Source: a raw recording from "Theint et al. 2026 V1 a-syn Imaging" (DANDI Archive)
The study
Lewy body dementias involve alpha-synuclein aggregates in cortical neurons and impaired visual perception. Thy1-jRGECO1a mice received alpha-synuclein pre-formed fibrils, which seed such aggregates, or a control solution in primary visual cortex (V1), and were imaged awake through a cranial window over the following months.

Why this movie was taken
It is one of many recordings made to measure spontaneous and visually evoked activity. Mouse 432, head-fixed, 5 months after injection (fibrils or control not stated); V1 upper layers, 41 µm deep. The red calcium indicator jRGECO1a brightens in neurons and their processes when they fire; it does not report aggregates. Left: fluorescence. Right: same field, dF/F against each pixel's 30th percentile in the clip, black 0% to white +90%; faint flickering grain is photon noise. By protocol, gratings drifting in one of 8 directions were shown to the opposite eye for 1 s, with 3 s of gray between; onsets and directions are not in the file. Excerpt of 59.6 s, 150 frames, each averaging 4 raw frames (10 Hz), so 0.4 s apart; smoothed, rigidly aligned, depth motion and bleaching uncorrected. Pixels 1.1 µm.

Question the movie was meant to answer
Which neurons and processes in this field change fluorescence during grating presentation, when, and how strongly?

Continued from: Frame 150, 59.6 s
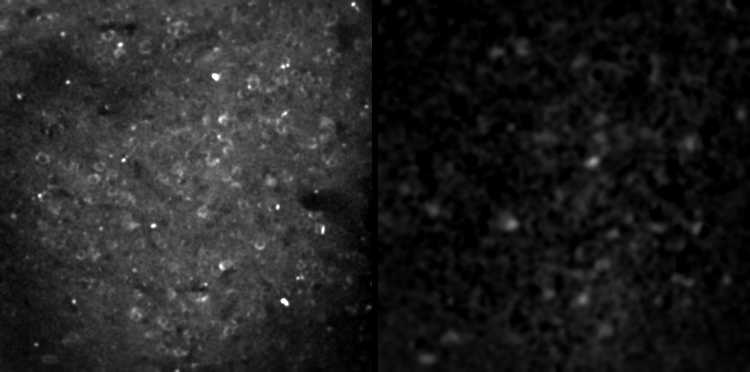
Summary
In upper V1, synaptic and local input make sparse sets of neurons spike. Calcium entry brightens jRGECO1a, and clearance dims it quickly: by half in 0.11 to 0.18 s in Thy1-jRGECO1a mice [PMC6181368], so second-long signals imply continued firing. Activity here followed a 4 s cycle with two phases about 2 s apart. A vessel-side pair 80 µm apart, often joined by a third cell, was raised at 0.0 s and then began again close to every 4 s (4.0, 8.0, 12.0, 16.4, 20.0, 24.0, 28.0 s and on to 56.4 s), weakly near 48.4 and 52.0 s. In the other phase the neuropil lifted broadly by roughly a tenth and a varying set of somata fired, among them three on the opposite side at 14.0, 23.2 and 34.0 s.

The neuropil usually stayed raised for 1 to 2 s per cycle, with lifts near 2, 6, 11, 14, 19, 23, 27, 30, 34, 39, 43, 48, 51, 54 and 58 s, some with smaller lifts between, and near-silent lulls such as 9.6, 16.8, 29.2, 36.8, 45.6 and 53.6 s. Depth motion explains little of this: inactive compact spots stay steady beside cells that brighten and dim in place, except for some unsteadiness around 39 to 40 s.

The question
Largely for which, when and how strongly; not for which phase is the grating. In this recording 35 of the 80 most changeable profiles had their strongest rhythm at 4 s, and so did the neuropil. In a recording of the same mouse before a black screen only 2 of 80 did, and the neuropil showed no such rhythm. The stimulus cycle therefore most likely drives much of this activity. The clustered cell rises in all 15 cycles, reaching the +90% display limit in several; in raw fluorescence its largest rises are about +150%. Other cells are selective: a lower vessel-side soma fires strongly only at 26.8 and 51.2 s, a central one mainly at 20.8 to 22.0 s, and a low one most at 39.2 and 54.8 s. Somata dominate; a few faint extensions are probable dendrites, and no axon can be identified.

Without onset times and directions the movie cannot say which phase follows grating onset, which follows its end, or whether the selective cells are direction-tuned. Display clipping makes the largest dF/F amplitudes lower bounds.

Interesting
1. Two groups fire 2 s out of step in each cycle. One may answer the grating and the other its end or the gray period, or a movement or arousal change triggered by the stimulus may drive one of them. Confidence in the two phases is high, in any assignment low. Stimulus timestamps, varied gray intervals, running speed and pupil size would separate these.

2. The pair's clustered cell fires once per cycle whatever direction was presumably shown, sometimes as the neuropil falls silent, as at 16.8 s, while other cells respond in only a few cycles. Untuned or offset-driven neurons beside direction-selective ones would explain this, with moderate confidence. Repeating each direction with logged order, and identifying inhibitory cells, would test it.

3. Many compact bright spots persist throughout without matching activity. Non-responsive jRGECO1a puncta in V1 neurons co-localise with the lysosomal marker LAMP-1 [PMC4846379], and the Thy1 lines accumulate it too [PMC6181368], so lysosomal indicator is likely; lipofuscin remains possible. Confidence that they are inactive is high, about identity moderate. Emission spectra, LAMP1 staining and indicator-negative mice would help; phospho-synuclein staining of the same tissue could test any association with aggregates.

